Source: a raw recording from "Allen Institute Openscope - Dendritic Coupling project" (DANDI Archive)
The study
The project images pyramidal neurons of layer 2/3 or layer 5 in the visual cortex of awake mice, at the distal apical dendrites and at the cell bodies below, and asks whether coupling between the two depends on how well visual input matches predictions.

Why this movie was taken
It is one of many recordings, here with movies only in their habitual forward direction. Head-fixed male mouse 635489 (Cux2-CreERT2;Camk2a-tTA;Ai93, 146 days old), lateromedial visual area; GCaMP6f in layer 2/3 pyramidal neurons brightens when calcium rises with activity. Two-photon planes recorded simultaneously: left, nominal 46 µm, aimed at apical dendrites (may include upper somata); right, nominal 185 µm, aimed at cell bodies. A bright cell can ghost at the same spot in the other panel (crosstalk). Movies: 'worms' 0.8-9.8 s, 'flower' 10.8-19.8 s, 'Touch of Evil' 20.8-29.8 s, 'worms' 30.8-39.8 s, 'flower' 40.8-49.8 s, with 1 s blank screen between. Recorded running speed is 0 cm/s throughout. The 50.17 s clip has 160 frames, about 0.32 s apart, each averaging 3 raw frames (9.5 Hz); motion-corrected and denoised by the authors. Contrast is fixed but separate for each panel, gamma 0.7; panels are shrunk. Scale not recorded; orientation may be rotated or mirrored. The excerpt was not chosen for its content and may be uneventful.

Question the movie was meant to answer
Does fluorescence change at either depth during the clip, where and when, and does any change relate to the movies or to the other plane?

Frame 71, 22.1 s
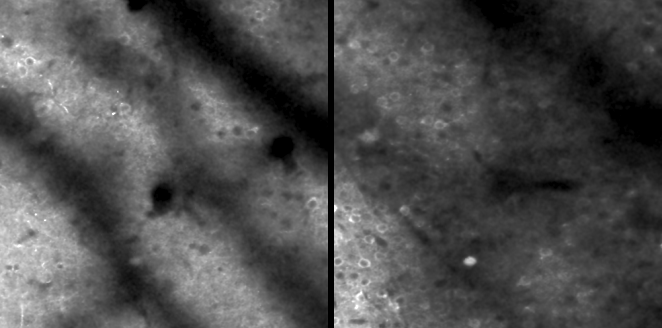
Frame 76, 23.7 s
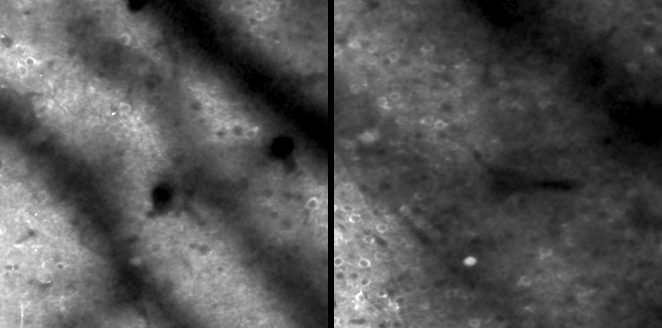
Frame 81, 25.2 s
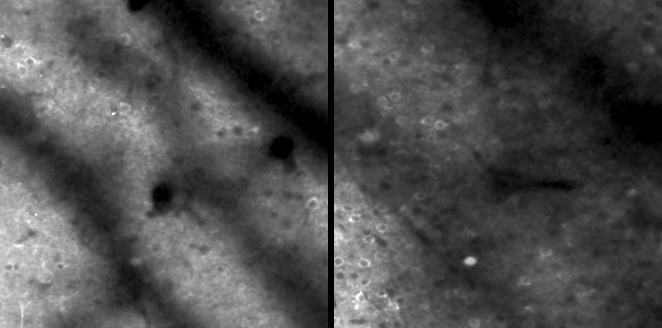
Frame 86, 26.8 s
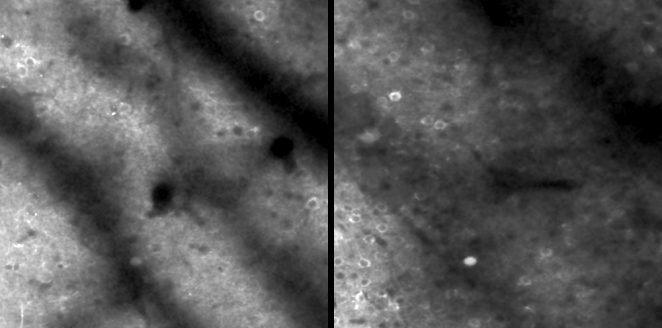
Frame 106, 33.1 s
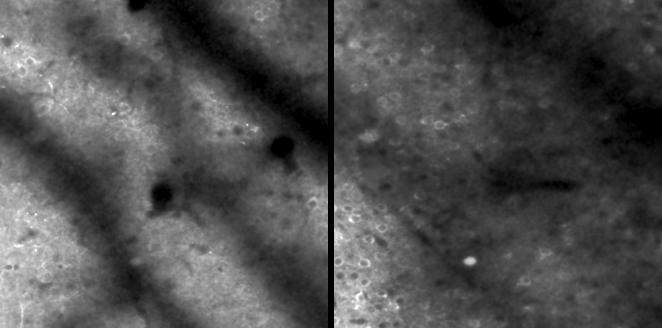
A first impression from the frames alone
The same dendritic segments take in calcium twice, about 10 s apart, the first time against a falling background. Seen: the segments brighten together at 22.1-23.0 s and in the same places at 32.2-33.8 s, each about 1.3-1.5 s after the onset of a different film. The first event peaks while broad neuropil is low, and no deep soma fires beneath it during either main rise. A few spikes of a deep soma roughly beneath at 23.7 s are followed only by a weak branch rise at 24.0 s. Inference: the branch may generate local dendritic spikes, or be invaded from a parent soma outside both planes. A locally generated tuft event decoupled from soma firing is what the study is looking for, but the parent is unknown.

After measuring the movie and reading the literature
One dendrite lights up repeatedly, parent cell unseen
In an awake mouse, one small branched dendrite near the brain surface took up calcium twice within about ten seconds and once in a recording the next day, but its cell body could not be identified, so these data cannot say whether the branch acted on its own.

What cannot be tested comes first. To call this a local dendritic spike needs an identified parent soma, and to call it decoupled needs many events. There are three main events, in one branch of one mouse, and no parent was found for any of them.

The observation itself holds. A small Y-shaped dendrite brightens at 22.1-23.0 s and in the same places at 32.2-33.1 s, each with a second peak about a second later. Main peaks exceed 14 robust deviations; motion is at most 0.05 pixel. The background is unusually low for only one of the four peaks.

It recurs in one of two other recordings of this mouse. Next day the same Y lights up once, matching at 0.81 against at most 0.45 at random places. Thirteen days later, at another nominal depth, no match beats chance. Repeatedly active thin shallow places occur in five of five other movies, so the kind is common, though those places were not checked by eye.

Processing could not have made the Y, but it shapes the timing. The branch seems to rise for three seconds beforehand; so do isolated events generally. The median of 57 has a symmetric pedestal of about 11%, ending at 3.2 s on both sides, and all twelve panels of the six movies show it in their median. Because it precedes events as much as it follows them, it is most likely the denoiser borrowing neighbouring frames (inference). That kernel reproduces the branch trace at r=0.994. Averaging three frames hides sub-second order, and denoising might also distort arm ratios. The excerpt was not selected for this event.

Beneath the branch, 0 of 13 deep spots within 40 pixels fire in the two main events, though 11 of them fire at other times. One does fire at 23.7 s, so the 24.0 s peak is confounded. The touching upper soma is silent. A deep soma 42 pixels away is the only one of 143 active spots near both the second event and the next-day one, yet it misses the first and next day leads by a second. With 140 um of layer 2/3 unimaged, silence below is weak evidence.

Against simple invasion from a soma, arm ratios change up to six-fold. But slice work shows unequal filling of sister branches in layer 2/3 cells (PMC8979587), and in layer 5 apparent branch-specific events are mostly near threshold (PMC6974354). All three events follow a film onset within 1.5 s, but seven of ten onsets gave none.

I favour ordinary tuft calcium with an unidentified parent, at about 60%.

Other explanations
1. Local dendritic spike without somatic firing: about 20%. For: 0 of 13 deep spots within 40 px fire in the main events; arms uneven. Against: nothing direct; the test it needs, an identified parent, cannot be run here.
2. Parent is the deep soma (18,114): about 8%. For: the only 1 of 143 active deep spots with an event at the second main event and also near the next-day one. Against: it misses the first event, and next day peaks at f66, about 1 s early, with the branch near pedestal.
3. Several unrelated cells or overlapping neurites: about 10%. For: uneven arms. Against: three joint events in one shape.
4. Upper soma (44,108): under 2%. It fires at f43 (813 units) without the Y, and gives -28 and 15 in the events.
5. Crosstalk: under 2% for the main events. Median deep-to-shallow leak is 12% (range 3-32% in 25 spots); co-located deep signal is at most 55 against 300-500 in the branch. At f76-77 deep spots of 141-238 units could add some 20-30 units (more at the highest leak).
6. Motion or focus: lateral motion excluded; a focus change limited to one branch is implausible, but not separately measured.
7. Film-onset response (overlaps with the others): rises start about 1.0, 1.4 and 0.7 s after onsets, so all 3 main events follow an onset. But only 3 of 10 onsets in the two same-field movies have one; 'worms' works in 2 of 3 showings and 'Touch of Evil' in 1 of 4, 'flower' in 0 of 3. Window chosen afterwards: not established.

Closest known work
Nearest opened: PMC6974354 (passages): soma, trunk and tuft calcium in V1 layer 5 neurons of awake mice. Tuft transients are almost always tuft-wide; branch-specific ones are rare (3.8%, 0.8% with a lower threshold), and small regions and spines can mimic them. It cites Smith 2013 and Palmer 2014 for local dendritic spikes in layer 2/3. Same: tuft calcium in awake visual cortex. Different: layer 5, V1, known parents.
PMC8979587 (opened, passages): backpropagating spikes fill sister apical branches of layer 2/3 cells unequally. Same: uneven branches. Different: slices, identified cells.
PMC10860604 (opened, passages): layer 2/3 and 5 dendrites and somata in separate recordings; cites local layer 2/3 bursts (Smith 2013) and compartments of about 10 um (Kerlin 2019).
PMC10192216 (opened, passages): the related single-plane dataset.
PMC9233502 (not opened; listed): layer 2/3 tuft and basal dendrites, auditory cortex.
Left as new: one further example, in area LM, recognisable the next day, without a known parent. No new principle.

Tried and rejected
Correlation of the branch trace with every deep pixel: maximum 0.79 against a circular-shift 95th percentile of 0.82, so no parent; this test has little power with two events and a shared pedestal. Far deep spot (297,192): largest peak about 25 s, silent next day. Slow pre-event ramp as biology: most likely denoiser spread. Rise at 13.3 s: neighbouring upper soma and a segment near (52,79), which overlaps arm (50,84) but not the Y. Film locking: 3 of 10, post hoc. The impulse fit also put impulses outside both clips; not used. Searches for the denoising method (16, 23, 31) returned no paper on it. Not runnable here: full session, undenoised frames, z-stack, statistics of locking.

